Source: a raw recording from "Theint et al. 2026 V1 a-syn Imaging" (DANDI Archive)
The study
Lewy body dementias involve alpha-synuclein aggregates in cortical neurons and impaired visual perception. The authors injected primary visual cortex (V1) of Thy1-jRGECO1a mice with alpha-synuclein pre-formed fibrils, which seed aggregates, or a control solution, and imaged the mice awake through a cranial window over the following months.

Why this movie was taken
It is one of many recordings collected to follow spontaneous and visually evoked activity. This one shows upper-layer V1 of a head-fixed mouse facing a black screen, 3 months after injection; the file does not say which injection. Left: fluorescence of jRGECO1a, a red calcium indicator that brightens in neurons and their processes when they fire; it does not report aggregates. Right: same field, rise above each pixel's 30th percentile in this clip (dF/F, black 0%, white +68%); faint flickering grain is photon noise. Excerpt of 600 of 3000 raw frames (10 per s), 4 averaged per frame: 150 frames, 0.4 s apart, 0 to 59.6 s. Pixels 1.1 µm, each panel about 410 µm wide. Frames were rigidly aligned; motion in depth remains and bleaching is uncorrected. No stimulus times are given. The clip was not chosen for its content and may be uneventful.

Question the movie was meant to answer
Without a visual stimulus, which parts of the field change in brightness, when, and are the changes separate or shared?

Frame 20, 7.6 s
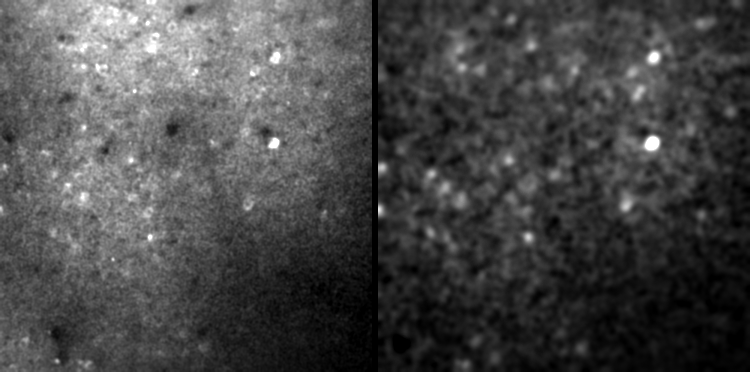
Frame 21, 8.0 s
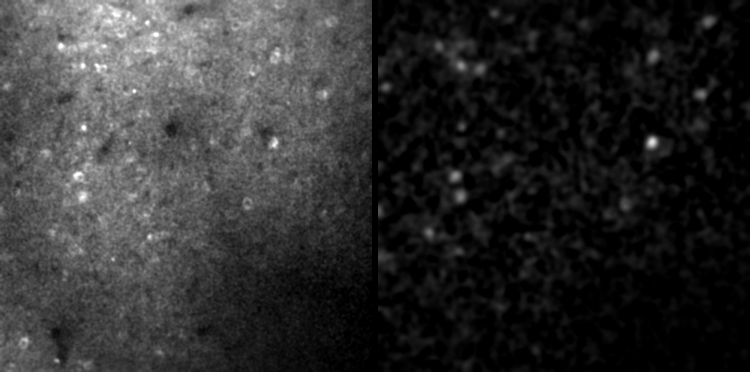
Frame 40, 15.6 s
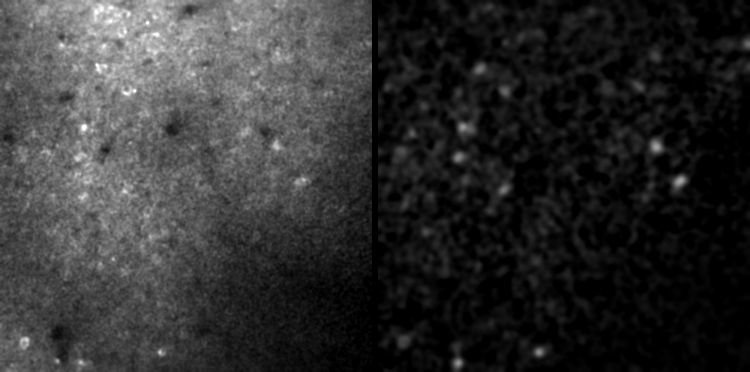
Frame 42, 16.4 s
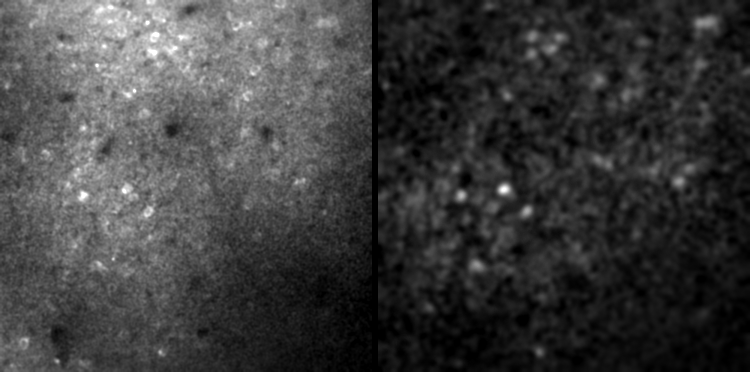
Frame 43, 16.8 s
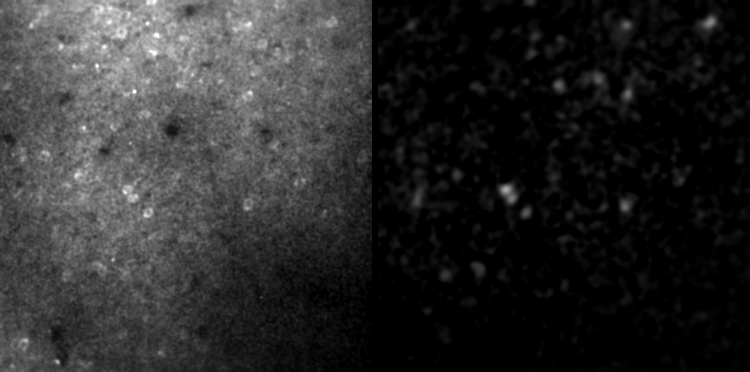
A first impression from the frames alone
A small cluster of neighbouring cells supplies many of the strong events and takes turns. Seen: different somata within one narrow strip are among the brightest at 3.2, 4.8, 8.4, 13.6, 25.2, 33.2, 35.6 and 42.4 s. The soma bright at 8.4 s matches the site bright at 35.6 and 42.4 s, a recurrence the notes do not link. Members usually peak in different frames. Inference: this may be a locally more excitable or interconnected group whose members alternate, or a patch of denser labelling and better focus. Clusters of overactive neurons are described near amyloid plaques in other mouse models; whether anything similar applies here cannot be told, since the injection is unknown.

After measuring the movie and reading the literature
Busy neighbouring brain cells, but no turn-taking
In one minute of mouse visual cortex activity, five cells in a narrow 75-micrometre strip supplied about a tenth of the large flashes, but they did not take turns, and whether their closeness is more than chance depends on how it is tested.

Neurons in upper visual cortex fire spontaneously in front of a black screen, and a few are always far busier than the rest. The first reader noticed that several of the brightest flashes in this minute came from one narrow column of neighbours, and suggested that they take turns as an excitable or interconnected group.

What could not be tested comes first. The injection is unknown and aggregates are not imaged, so no link to disease can be drawn. No opened movie shows the same field, so persistence across sessions is untestable. Mechanism is untested. The source paper could not be opened.

The first half of the claim holds, narrowly. Five cell bodies sit in a strip about 10 by 75 µm. One of them is the strongest of 363 sites at 3.2, 8.4, 25.2, 33.2 and 35.6 s, and the same cell is bright at 8.4, 35.6 and 42.4 s. But they supply 25 of 262 large events, and only 2 of the 40 largest. Three of the five stay clearly active in the second half-minute. The picture was steady at the event frames, though one cell, (83,128), partly follows focus.

The turn-taking is not there. Two or more members are active in 51 frames against 48 expected, and 23 against 17 at a stricter threshold, a slight excess (p 0.028). Three light up together at 25.2 s. The same test caught artificial alternation in 100 of 100 trials; the order of firing is random (31 of 36 switches, 29.3 expected). Order faster than 0.4 s is hidden by averaging.

Is the strip a special patch? The tests disagree. For: 4.6 events per site against 2.6 for sites equally well resolved, with a search-corrected p of 0.016; and a vertical window chosen from the first half keeps an excess in the second (2.0 against 1.1, p 0.026). Against: circular windows, and scans of the 10 or 20 most active sites, show nothing; horizontal and circular windows chosen the same way fail in the second half (p 0.73); and the field-wide similarity of neighbours disappears once visibility is removed (p 0.023 to 0.28). No strip like it appears in 0 of 5 other movies, yet clumps of other shapes pass p<0.05 in 4 of 5, uncorrected. The shape was chosen after looking, in 60 of 300 s.

My reading, about 70%, is ordinary highly active neurons, probably adjacent by chance (inference), with weak shared activity not excluded. Neighbouring cortical cells were already known to behave individually (PMC6658836); nothing general is left as new. The amyloid comparison is a lead only.

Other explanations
1. Locally more excitable or commonly driven patch without alternation: about 17%. For: contrast-matched excess, vertical split-half test, slight coincidence excess, (87,178) correlating 0.24-0.27 with three members. Against: one field of six, depends on window shape and statistic, (78,176) and (81,157) nearly stop in the second half.
2. Labelling, focus or visibility patch alone: about 11%. For: rate follows quiet contrast (rho 0.52 here, 0.35-0.52 in 6 of 6), 5 of 8 strip ROIs in the top 26% of contrast, field-wide clustering vanishes when this is removed. Against: the strip's own excess survives matching; (81,157) and (87,178) have only median contrast.
3. Turn-taking by inhibition or sequential activation: about 1%. Tested and not found at 0.4 s. Alternation faster than 0.4 s is untested. The -0.24 correlation of (87,178) with (82,196) falls to -0.12 to -0.16 (p 0.11-0.17) once local-background subtraction is replaced.
4. Motion or depth as cause of the whole pattern: about 1%; may contribute to (83,128).
5. Alpha-synuclein or injection effect: untestable here; treatment unknown, no aggregate channel.

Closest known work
Nearest opened: PMC6658836 (passages), adjacent cortical neurons in anaesthetised rat S1 have rather individual spike correlation patterns. Same: neighbours do not act as one unit. Differs: species, area, state, method. Left as new: nothing general; only this strip.
PMC8376248 (passages): spontaneous ensembles in mouse V1 L2/3 tested with circular shifts; no strip or alternation in the passages read.
PMC4974656 (passages): V1 tuning similarity falls with a 38 µm length constant; tuning, not rate.
PMC8651654 (passages): highly active neurons (>4 transients/min) in wild-type and more often in APPPS1 mice; activity fluctuations independent of plaque proximity, though aberrant activity was more likely to persist near plaques.
PMC8643497 (passages): striatal fibrils raise spontaneous activity in S1 L2/3; correlations unchanged at rest.
Busche et al., clusters of hyperactive neurons near plaques: seen only as a reference, not opened; a lead.

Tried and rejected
Turn-taking by overlap, correlation, lag and switch counts: none significantly below chance; positive control 100/100. Background subtraction as a source of negative correlation: found (-0.066 at 12-25 px), traces redone. Scans with three shapes, several thresholds, noise- and contrast-matched permutation: mixed; an implanted cluster was found at p<0.001. Split-half windows: vertical passes, horizontal and circle fail. In other movies 3 of 15 such split-half tests gave p<0.05 (two in rec_16236198, one in rec_16236202, both mouse 758), so persistent active clumps are not special to this strip. Matching to other sessions of mouse 758: no overlap.
Processing: the excerpt is 60 of 300 s, so rank and clustering may be a property of this minute. Averaging 4 frames hides order below 0.4 s and makes coincidences easier. The 30th-percentile baseline of the right panel lowers apparent dF/F in often-active cells; I recomputed from the left panel, also with a 30th-percentile baseline. Single plane, no projection. None of these creates ring-shaped somata. ROIs were activity peaks, so silent cells are missed.

